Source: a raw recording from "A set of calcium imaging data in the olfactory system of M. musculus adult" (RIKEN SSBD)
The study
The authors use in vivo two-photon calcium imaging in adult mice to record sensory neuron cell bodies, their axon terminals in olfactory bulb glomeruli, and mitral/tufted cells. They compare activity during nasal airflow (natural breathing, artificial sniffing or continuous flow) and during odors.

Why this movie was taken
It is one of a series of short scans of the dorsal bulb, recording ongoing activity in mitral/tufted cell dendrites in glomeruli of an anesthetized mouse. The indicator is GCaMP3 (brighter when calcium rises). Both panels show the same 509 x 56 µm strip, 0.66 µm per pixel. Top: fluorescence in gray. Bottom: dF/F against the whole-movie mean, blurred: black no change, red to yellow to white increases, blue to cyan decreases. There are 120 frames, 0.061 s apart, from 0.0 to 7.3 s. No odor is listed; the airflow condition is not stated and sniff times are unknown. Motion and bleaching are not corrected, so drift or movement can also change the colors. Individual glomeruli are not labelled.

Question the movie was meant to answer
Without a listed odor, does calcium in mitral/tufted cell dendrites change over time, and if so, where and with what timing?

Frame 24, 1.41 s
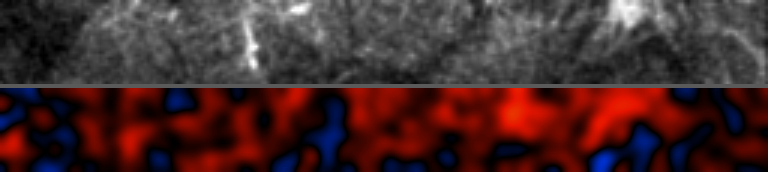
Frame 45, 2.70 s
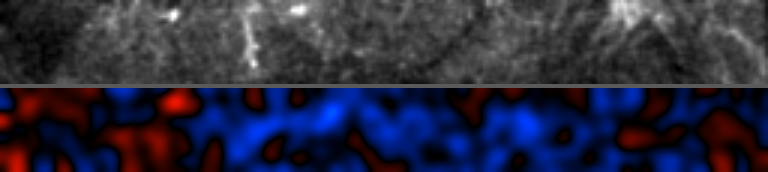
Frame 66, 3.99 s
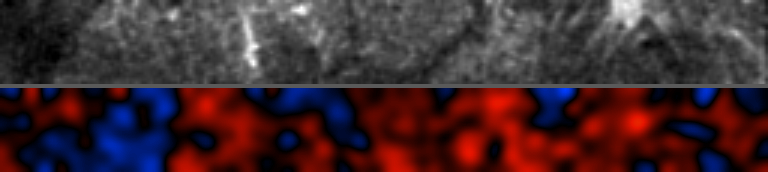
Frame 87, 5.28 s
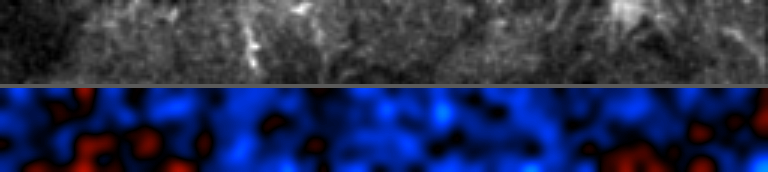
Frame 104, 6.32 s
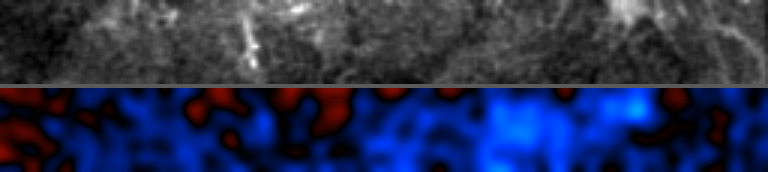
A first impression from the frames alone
A narrow territory goes from seconds of low calcium to seconds of high calcium, opposite to the centre. Seen: at 2.09, 2.27, 3.31, 3.99 and 4.17 s this patch is below its mean, with a nearly straight edge against a raised central neuropil. At 5.40, 5.83, 6.01, 6.26, 6.44 and 6.87 s it is raised while the centre is mostly lower, with the edge in about the same place. The kymograph shows raised values to about 1.2 s, mostly low values to about 5.2 s apart from brief rises, then mostly raised values to about 6.9 s. The edge lies beside a dark line in the gray image. Bleaching predicts the opposite late trend. Inference: one glomerulus may switch slowly between excitability states, through tonic periglomerular inhibition, slow shared depolarization of sister mitral/tufted cells or neuromodulation, while it still follows the fast rhythm. The opposition to the centre could reflect lateral inhibition. A slow focus change across a glomerular edge is the main alternative.

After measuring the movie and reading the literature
One glomerulus brightens late while neighbours fade
In one 7-second scan with no odor listed, fluorescence in a single small cluster of mitral and tufted cell branches went once from a low phase to a high phase while keeping the 2.7-per-second rhythm of the strip, but it was not reliably opposite to its neighbour and this confined change was not found in two other strips.

Three tests that would decide the cause could not be run: a focal stack, a breathing trace and a repeat scan of this glomerulus. Two that could be run went against the first reader's interpretation: the slow change is not reliably opposite to the centre, and 0 of 2 sister strips show a change confined to one territory.

Apical dendrites of sister mitral and tufted cells share one glomerulus. Here one such territory, about 22 raw pixels (45 µm) wide, averages 4% below its mean from 1.3 to 5.2 s and 5.6% above it from 5.3 to 6.95 s, then falls. Its halves agree, r 0.96. The late-minus-early map changes sign within a few pixels of the dark line at column 116, and a full-field scan of the same place shows a separate rounded glomerulus there. The 2.7 Hz rhythm of the strip continues in it. This is one change in one glomerulus.

Lateral motion is at most 0.1 raw pixel. Contrast of the slender process and of a bright spot keeps falling while the patch rises. Patch texture is slightly less alike between low and high epochs than between two low epochs (0.984-0.989 against 0.995), so a slow focus change is unlikely but open.

The cited frames show opposition at 10 of 11 times, but they are an excerpt; over all later frames 43% are opposite. The slow patch-centre correlation is -0.45 raw, 0.02 or -0.10 detrended, and +0.51 in another measure. The patch is negatively related to the right territory in two measures (-0.52, -0.41). No territory pair in three movies, 0 of 30, falls below -0.5.

Processing matters. Because dF/F is taken against the whole-movie mean, any late rise must be balanced by low values, and bleaching turns neighbours blue late. The start brightening, common to three strips, supplies much of the early high. Blur of 5 µm softens the edge but could not create a glomerular outline; the gray panel shows the same change.

In the main movie 0 of 4 adjacent territory pairs are related, but in each sister strip 3 of 4 are, so independence is not a general rule here. The patch's slow range is not exceptional.

The nearest paper opened, PMC5776129, reports spontaneous seconds-long depolarizations in mitral cells in slices. What is left as new is a single in vivo example with a glomerular outline. Cause and mechanism are untested; the source paper could not be read.

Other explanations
1. Slow axial focus change across the edge (about 15%). For: ends at an anatomical edge; no z-stack; patch texture gain tracks slow brightness (r 0.70) and the slender process weakly (r 0.55); texture slightly less alike between low and high (0.984-0.989) than between two low epochs (0.995). Against: process contrast falls steadily (0.316, 0.311, 0.296, 0.288), spot contrast too (0.410 to 0.403) while the patch rises; shifts <=0.1 px. 
2. True slow opposition through lateral inhibition (about 6%). For: raw r -0.45 in 1.2-6.9 s; patch against right territory -0.52 (3-sniff means) and -0.41; left against L1 -0.71 and left against right -0.61 in 3-sniff means, but 0.08 and -0.08 under the other filter. Against: patch-centre 0.02 and -0.10 detrended, +0.51 in 3-sniff means; 0 of 30 pairs below -0.5. 7.3 s is too short to exclude it. 
3. Glomerular excitability state (about 8%, overlaps with the main explanation). For: baseline and cycle amplitude correlate, r 0.49. Against: so does the centre (0.41); amplitude in the late raised period is 9.9-20, not highest; two-level switching not shown. 
4. Shot noise or display artefact (<2%): halves agree. Gray and color panels agree r 1.0 but are not independent. 
5. Blood volume change (about 4%): untested.

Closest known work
Nearest: PMC5776129 (opened): mitral cells in mouse bulb slices show spontaneous long-lasting depolarizations with bursts at about 0.2-0.3 Hz; slow oscillations under receptor blockers last seconds and need an intact apical dendrite. Same: main bulb, spontaneous, seconds-long. Differs: slice electrophysiology in single cells, no glomerular map, no breathing. Left as new: one in vivo example with a glomerular outline, unrelated to the adjacent territory. 
PMC6597857 (opened): mitral/tufted GCaMP in vivo under artificial inhalation; baseline levels in individual cells 'could fluctuate over the course of a trial'. Differs: single cells, not one glomerulus against its neighbour. 
PMC7244196 (opened): accessory bulb glomeruli show distinct, glomerulus-specific infra-slow calcium rhythms. Differs: accessory bulb, awake, not breathing-locked, minutes of recording. 
PMC3610170 (opened): GCaMP2 mitral/tufted signals follow breathing even in clean air; trial-to-trial amplitude variation is correlated across glomeruli. Differs: global, across trials. 
PMC7378796 (opened): baseline sniff-locking of sensory terminals and mitral/tufted cells; passages read concern the rhythm, not slow drift.

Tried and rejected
- My earlier reading that each glomerulus has its own slow fluctuation: withdrawn. It holds for 0 of 4 adjacent pairs being related in the main movie, but 3 of 4 are related in each sister strip. 
- My earlier statement that no tile pairs have slow r < -0.6: it included the shared onset brightening. After 1.2 s, 1.6%, 0.4% and 1.4% of tile pairs do, against 30.5%, 20.3% and 22.7% above +0.6. 
- Movie 19 as a repeat: withdrawn; after 1.2 s and detrending its territory e has slow SD only 1.1% and follows its neighbour (r 0.87). 
- Opposition by low-pass correlation with three trend treatments: sign depends on the trend removed. The exponential fit partly absorbs the patch's own slow signal (tau at the 1.5 s limit). 
- A roughly 1.1 s sub-rhythm in patch cycles: spectral peak 3.8 times the median, other territories 2.3-4.6. 
- Alternation of large and small cycles: lag-1 r 0.07. 
- Two territories in the sister strips have poor split-half agreement (movie 19 d -0.66, movie 37 a 0.35), so their pair values are weak.

